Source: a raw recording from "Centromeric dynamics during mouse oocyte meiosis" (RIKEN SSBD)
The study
The collection holds confocal time-lapses of mouse oocytes in meiosis, covering SUMO, PIAS ligases, Sgo2 and PP2A at centromeres, and centromeric cohesion.

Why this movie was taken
It is one of several recordings of tagged SUMO2 or SUMO3, each in a conjugatable (gg) or non-conjugatable (ga) form, apparently so that signal depending on attachment to proteins can be told from free SUMO. This oocyte expresses SUMO2 gg, according to the folder name. Green is tagged SUMO2; magenta is unnamed here but probably H2B-mCherry (chromosomes). No drug or other treatment is stated. There is one panel: a maximum projection of 10 planes 2.7 µm apart, so depth is lost and objects at different heights can overlap. The field is 30 µm (0.085 µm per pixel), with 15 frames about 9.41 min apart, 0 to 131.7 min. Time zero is the start of this recording, one of two probably consecutive parts; the meiotic stage then is not recorded. Contrast is fixed per channel, images are smoothed, bleaching is uncorrected, and whole-field jumps are probably re-centring.

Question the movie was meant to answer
Where is conjugatable SUMO2 relative to the chromosomes, and does its distribution or level change over time?

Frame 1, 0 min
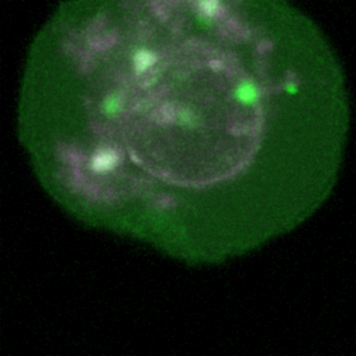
The oocyte appears to be in prophase I arrest, with its nucleus, the germinal vesicle, still intact. At the stated scale the SUMO2-filled body is about 28 µm wide, too small for a whole fully grown mouse oocyte but right for its germinal vesicle. The dark surroundings are therefore probably cytoplasm, where SUMO2 is much scarcer.

Inside, a sphere about 11 µm across is probably the nucleolus, rimmed by the presumed H2B signal. In this projection SUMO2 is about as strong over it as over the nucleoplasm, which also lies above and below it. Such a chromatin rim resembles the surrounded-nucleolus state of oocytes that are transcriptionally quiet and competent to mature. The remaining chromatin lies in loose clumps. Some intense SUMO2 foci coincide with compact chromatin, possibly pericentromeric heterochromatin, where SUMO is deposited in other mouse oocytes [PMC9194678]. Others carry little chromatin signal. They are unlikely to be PML bodies, which mouse oocytes lack [PMC9194678], and may be another nuclear body or a product of the tagged SUMO2, though projection can stack separate structures.

SUMO2 ending in diglycine can be attached to lysines of target proteins by E1, Ubc9 and ligases such as PIAS, and removed by SENP proteases. The foci may therefore be concentrated conjugates, while the diffuse pool could be free or attached; the non-conjugatable form is the needed comparison. On meiotic resumption, Cdk1 normally drives chromosome condensation and envelope breakdown. The recording can test whether SUMO2 then disperses or stays with chromosomes.

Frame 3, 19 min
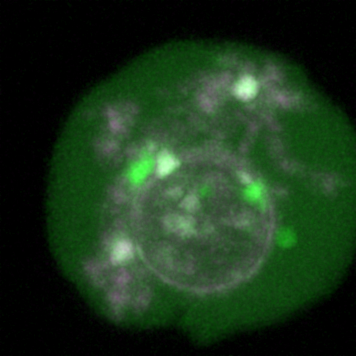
The oocyte is still arrested with its germinal vesicle closed: SUMO2 fills the nucleoplasm at about the same level, ends sharply at the nuclear boundary and has not spilled into the cytoplasm. The envelope is being deformed, however, as a shallow dent seen at the start becomes a narrow cleft. Cytoskeletal forces that push on the nucleus in other oocytes could cause this; it might also precede breakdown, but one fold cannot show that.

The two kinds of SUMO2 foci behave differently. The three large chromatin-associated foci roughly keep their arrangement, as expected if SUMO2 is held on anchored heterochromatin. A chromatin-poor focus moves from about 4.6 to 2.2 µm from its chromatin-rich neighbour in projection, and another appears in a new place beside the nucleolus, though its identity between frames is uncertain. This fits mobile nuclear bodies, although movement in depth could contribute. Chromatin remains in loose clumps and strands, without clear condensation.

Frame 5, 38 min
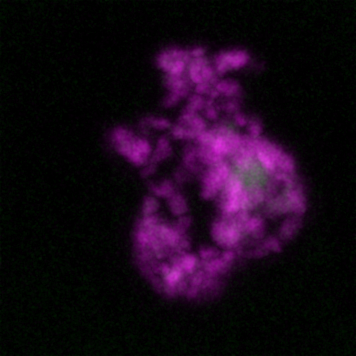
The oocyte has resumed meiosis: germinal vesicle breakdown occurs between 28 and 38 min, and SUMO2 falls sharply before it. By 28 min the nucleus still has a defined boundary and has largely lost its cleft, but its nucleoplasmic SUMO2 has halved and nearly all bright foci have faded, while compact chromatin clumps remain. SUMO2 also rises in the cytoplasm around the still closed nucleus, so at least part of the pool is leaking or being exported. Loosening of nuclear pores would do this: in the cells examined so far, breakdown begins with partial permeability that passes proteins up to about 70 kDa [PMC7028370]. SENP-driven deconjugation could feed the leak by releasing SUMO2 from the foci. Bleaching is unlikely, because the closed nucleus had not dimmed before. Chromatin and the nucleolar region keep more SUMO2 than the surrounding nucleoplasm.

By 38 min the diffuse nuclear pool and rounded nucleolar outline are gone, and cytoplasmic SUMO2 has risen further, as expected for dilution into a far larger volume. The chromatin has drawn inward into thick, intense, connected masses, consistent with Cdk1-driven condensation. SUMO2 has not left it completely: a weak signal follows the chromatin masses, several times the cytoplasmic level, and is strongest in a broad patch that may be nucleolar remnant. No separate centromeric foci are visible.

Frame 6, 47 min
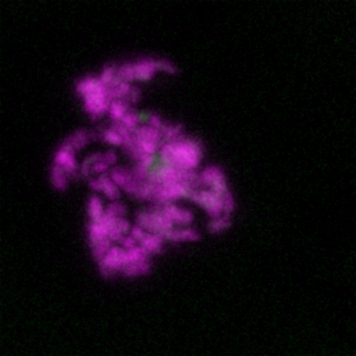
The oocyte is still gathering its chromatin after germinal vesicle breakdown. In projection, the chromatin's extent shrinks modestly, from about 17 × 21 to 15 × 19 µm, as thick arms and lobes fold closer together. A broad curved chromatin shell, possibly left around the former nucleolus, gives way to a dense mass and a separate curved lobe. Continuing condensation and loss of nucleolar support could produce this; early microtubule or actin forces may also pull on the chromatin, but neither is labelled. Individual bivalents cannot yet be distinguished.

The diffuse nuclear SUMO2 pool does not recover, but SUMO2 still coats the chromatin weakly: its signal follows the H2B pattern and is about as strong as at 38 min, well above the cytoplasm. Free SUMO2 should have diffused away by now, so this fraction is probably conjugated to or bound by chromatin proteins. Two brighter patches stand out, spaced much as a strong and a barely visible one were at 38 min, and probably persist; the main one is smaller. Both lie where H2B signal is weak, favouring nucleolar or other nuclear remnants over centromeres, although projection leaves this uncertain.

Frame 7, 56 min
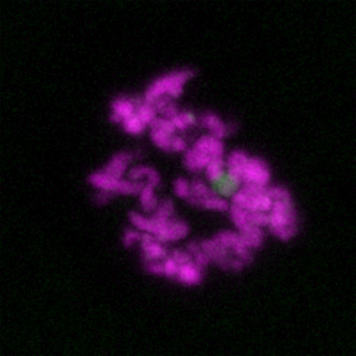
The oocyte's chromatin is now separating into individual pieces more than it is drawing together. The dense mass has opened into thicker, better-defined lobes and curved strands around chromatin-poor gaps, and its overall extent is about 18 × 18 µm, so the earlier inward gathering has not continued in projection. Ongoing condensin-driven compaction probably resolves the bivalents. A growing microtubule ball could also push them outward, as in other mouse oocytes after breakdown, but rotation of the cluster could expose similar gaps. Most chromosomes still overlap.

SUMO2 remains weakly spread over the separating chromatin, several times above the cytoplasm and only slightly lower than at 47 min, so some stays attached as the chromosomes condense. Its main patch is now a brighter, rounded body about 2 µm across, nestled between lobes. The smaller patch persists, now over chromatin in projection, and their spacing grows from about 4 to 6.4 µm, so they are not parts of one rigid structure. Renewed SUMO2 recruitment or coalescing remnants could explain the larger body; with planes 2.7 µm apart, better sampling could too. A single round body still favours a nuclear-body or nucleolar remnant over a set of centromeres.

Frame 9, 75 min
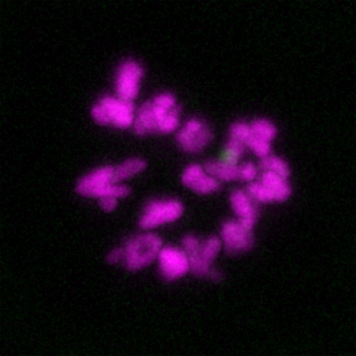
The oocyte is now resolving its chromatin into individual bivalents, about 40 min after germinal vesicle breakdown. The long strands have shortened into stout, smooth-edged bodies: one isolated rod is about 3.7 × 2.3 µm, and a neighbour is ring-shaped, as bivalents with two crossovers can be, though projected arms could also close a loop. The gaps open mostly by 66 min; further shortening follows. Because the overall extent barely grows (about 18 × 19 µm), condensin-driven compaction explains the gaps better than strong outward pushing. Many chromosomes lie around a chromatin-poor interior, as they would on an early microtubule ball, but several sit inside and some still overlap.

SUMO2 is leaving the condensing chromosomes: its weak coat still follows the bivalents but falls to about half its 56-min level by 75 min, while their H2B signal rises and the cytoplasmic SUMO2 signal stays level. Deconjugation or loss of modified proteins during condensation would fit. The main SUMO2 body loses about half its signal by 66 min and then holds steady beside a chromosome; the smaller patch is no longer detectable. Its fall may reflect shrinkage or plane sampling. The coat shows no clear centromeric foci.

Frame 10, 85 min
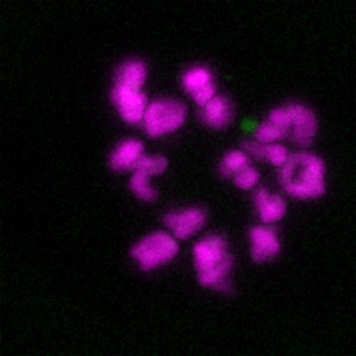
The oocyte is spreading its bivalents around an increasingly clear central space, roughly 50 min after germinal vesicle breakdown. The chromosome on the right of that space has moved outward relative to its neighbours, and most others now form a broken ring, although one rod still lies toward the inside. The overall extent changes little (about 18 × 20 µm), so this is mainly rearrangement. It resembles other mouse oocytes in which a growing microtubule ball carries chromosomes to its surface, but microtubules are unlabelled and rotation could contribute. Bivalents are also smoother and better separated; one on the outer edge shows a clear ring, consistent with two crossovers, while the earlier ring now looks filled, probably by tilt or compaction.

The SUMO2 body, just over 1 µm across, is as bright as at 75 min but now lies in a gap between chromosomes, clear of overlying H2B. It is therefore a stable structure that does not stay with one chromosome, and not a centromere. The bivalents keep only a faint SUMO2 coat, about two-thirds of its level at 75 min, so SUMO2 is still being lost from chromatin while the body holds.

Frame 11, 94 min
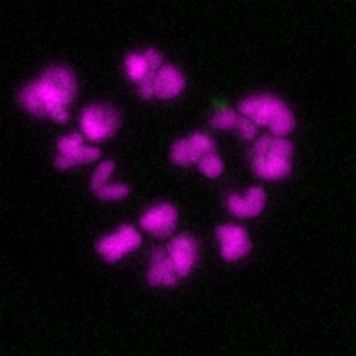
The oocyte is now spreading part of its bivalent ring outward, about an hour after germinal vesicle breakdown. The upper-left bivalents move roughly 2-4 µm away from the rest, up to about 0.45 µm/min, while those on the right and below largely keep their spacing. The overall extent therefore grows from about 18 to 23 µm along one axis but stays near 20 µm along the other, and the central space widens. Unlike the earlier rearrangement, this is real spreading in projection. A growing microtubule ball, which carries chromosomes to its surface in other mouse oocytes, probably drives it; uneven growth or partial tilting could explain the one-sidedness.

One bivalent on the left now separates clearly from its neighbour as an open V, with two similar arms. The outer ring has filled in, probably by tilt or compaction.

The SUMO2 body has lost about half its signal, lies at a chromosome's edge and keeps its place within the right-hand group. After holding steady it may now be dissolving, although it could also sit between planes. The bivalents' SUMO2 coat continues to fade, to about two-thirds of its level at 85 min, and is barely above the cytoplasm.

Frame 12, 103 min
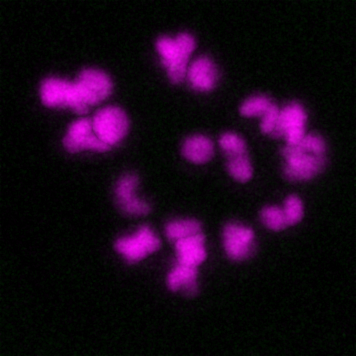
The oocyte is still spreading its bivalents, about 65-75 min after germinal vesicle breakdown, and now on more sides. Their extent grows from about 20 to 22.5 µm along the axis that had not widened before, and only from 23 to 24 µm along the other. On the left, the gap between the open-V bivalent and the group above it widens from about 4 to 6 µm, while the lower-right V moves outward. This weakens the one-sided reading at 94 min and fits a growing microtubule ball, though neighbouring bivalents move unequally and tilting may contribute.

The central cluster resolves into two bivalents, one round and one a two-lobed rod, whose centres separate from about 2 to 3.3 µm. They may sit on the near or far face of such a ball, appearing central only in projection. The rod's lobes are probably homologues joined by a chiasma; its shape does not establish spindle tension.

The SUMO2 body is no longer detectable, through loss or missed sampling. Only a trace of SUMO2 still follows the bivalents, roughly a sixth of its level at 47 min, and no centromeric foci appear.

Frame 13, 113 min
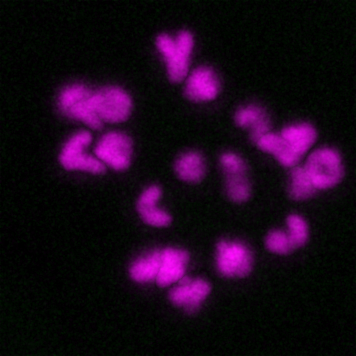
The oocyte is now mainly rearranging its bivalents, about 75-85 min after germinal vesicle breakdown. Their extent stays near 24 µm along one axis and grows only from 22.5 to 24 µm along the other, largely because the uppermost V lags a shift shared by most others. A curved bivalent on the left comes about 2.3 µm closer to the round central one, while the far-right group moves outward. Such unequal movement fits chromosomes sliding or being carried along a microtubule ball better than uniform expansion, though its turning could look similar. The curved bivalent also sharpens, suggesting it changed depth.

The right-hand ring now shows a clear hole, consistent with two crossovers, and several Vs have sharper arms; further compaction and changed tilt both probably contribute.

The SUMO2 body is undetectable again, making its loss likelier than one missed plane. The SUMO2 that coated the bivalents is almost gone too, at about a tenth of its 47-min level, although cytoplasmic SUMO2 has not fallen. Weak centromeric conjugates could still lie below this contrast.

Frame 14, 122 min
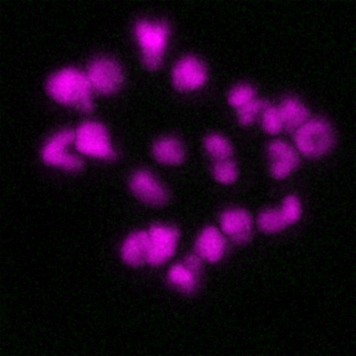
The oocyte is still turning and redistributing its bivalents, about 85-95 min after germinal vesicle breakdown, without spreading them further: their extent stays near 24-25 µm. The intense square body at the lower edge resolves into two bodies about 2.7 µm apart. This is almost certainly two stacked bivalents sliding apart, not homologues separating, which in mouse oocytes normally comes hours later; about 19-20 bodies can now be traced, close to the expected 20 bivalents.

Elsewhere the uppermost V draws away from its round neighbour (about 3.2 to 4.2 µm), while the curved bivalent near the centre closes on the round central one (about 4.7 to 3.5 µm). Such mixed movement again fits chromosomes carried individually over an unlabelled microtubule ball. The V becomes a wedge and the curved bivalent a straight rod, probably by tilting rather than structural change.

The SUMO2 body is absent for a third frame, strengthening the case that it has been lost. SUMO2 on the bivalents is now close to the detection limit, so its slow release from chromatin is nearly complete.

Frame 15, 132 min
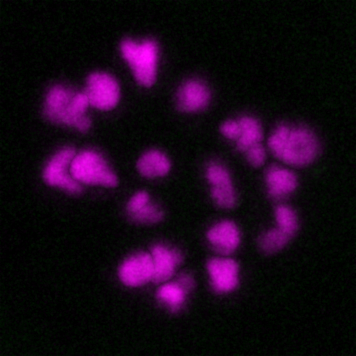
The oocyte ends the recording still redistributing its bivalents, about 95-105 min after germinal vesicle breakdown, with no net spreading: one axis shrinks from about 25 to 23.5 µm and the other is unchanged. On the right, the ring-shaped bivalent closes on and overlaps its neighbour, while near the lower edge two bivalents swing from a diagonal to an in-line arrangement. The round central bivalent and the two-lobed rod draw apart (about 4.5 to 5.9 µm). Such mixed movements still fit chromosomes carried over a microtubule ball, probably by motors and early, unstable attachments. No metaphase plate or homologue separation is visible.

The uppermost wedge again shows two arms, supporting tilting as the cause of its earlier change.

The SUMO2 body stays undetectable for a fourth frame, and SUMO2 on the bivalents is down to about a twentieth of its 47-min level. This oocyte thus loses its SUMO2 in two steps: the diffuse nuclear pool around breakdown, then the chromatin-associated part over roughly the next hour and a half. No centromeric recruitment is visible; weak conjugates remain possible, and the non-conjugatable form is needed to judge attachment.

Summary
This oocyte leaves prophase I arrest and reaches early prometaphase I while losing its nuclear SUMO2 in two steps. At 0-19 min its germinal vesicle is closed, with SUMO2 throughout the nucleoplasm and in bright foci, some on compact chromatin and others chromatin-poor. By 28 min the nucleoplasmic pool has halved and nearly all foci have faded inside a still defined boundary, while SUMO2 rises in the cytoplasm outside it; germinal vesicle breakdown follows by 38 min and dilutes the rest. A weak SUMO2 coat stays on the chromatin and then fades, halving about every 20 min from 47 min, until almost nothing is left at 122-132 min.

The chromatin, marked by presumed H2B, thickens into connected masses (38-47 min), opens into lobes (56 min) and resolves into compact bivalents by about 75 min, as Cdk1- and condensin-driven condensation would do. The bivalents surround an increasingly clear space, spread to about 24 µm by 103-113 min, then mainly rearrange until 132 min. An unlabelled microtubule ball probably carries them. A small SUMO2 body persists beside or between chromosomes until 94 min. No metaphase plate or homologue separation is seen.

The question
The movie answers this largely. Conjugatable SUMO2 first fills the germinal vesicle and is enriched on some compact chromatin; the diffuse pool is lost around breakdown, and a chromatin-wide coat remains, falling to about half its 56-min level by 75 min, a sixth of its 47-min level by 103 min and a twentieth by 132 min. Bleed-through of H2B or bleaching does not explain this, because H2B stays strong, cytoplasmic SUMO2 does not fall, and the closed nucleus did not dim under the same imaging. A sister oocyte with SUMO2 gg also keeps a fading coat after breakdown. In one oocyte with the non-conjugatable form, recorded after breakdown, SUMO2 does not follow the chromosomes, which suggests that the coat depends on conjugation, although one control is few.

No centromeric SUMO2 is visible here. That is partly a limit of contrast: in the more sensitive continuation of the sister recording, small SUMO2 foci sit on some bivalents. Without a centromere marker their position cannot be assigned. Lower local signal does not establish lower total SUMO2, and later stages are not covered here.

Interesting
First, SUMO2 falls by 28 min, before the nuclear boundary disappears, and cytoplasmic SUMO2 rises at the same time. Leakage through loosening pores, an early step of breakdown in other cells [PMC7028370], fits best; deconjugation may add to it. I am fairly confident of the order, less of the cause. The sister nucleus is still full in its last closed frame, so the step is brief and was caught once. An inert nuclear reporter and an envelope marker, imaged every minute with and without SENP inhibition, would test this.

Second, SUMO2 leaves chromatin slowly rather than at breakdown, while the chromosomes condense. Other work also finds SUMO around chromosomes after meiotic resumption [PMC9194678]. Progressive deconjugation is my guess; SENP inhibition, or SUMO2 ga recorded through breakdown, would test it.

Third, a SUMO2 body outlasts breakdown by roughly an hour, holding steady at 66-85 min, halving by 94 min and then gone; the sister oocyte has a similar body to the end of its first recording. Mouse oocytes lack PML bodies [PMC9194678], so a nucleolar remnant or other condensate is likelier. Its identity is uncertain; finer sectioning with a nucleolar marker would help.

Fourth, bivalents spread from 94 min, then move unequally with little net expansion, suggesting growth of a microtubule ball followed by individual transport. My confidence is moderate, since tilting confounds projections. Three-dimensional tracking with labelled microtubules and kinetochores, with nocodazole treatment, would test it.

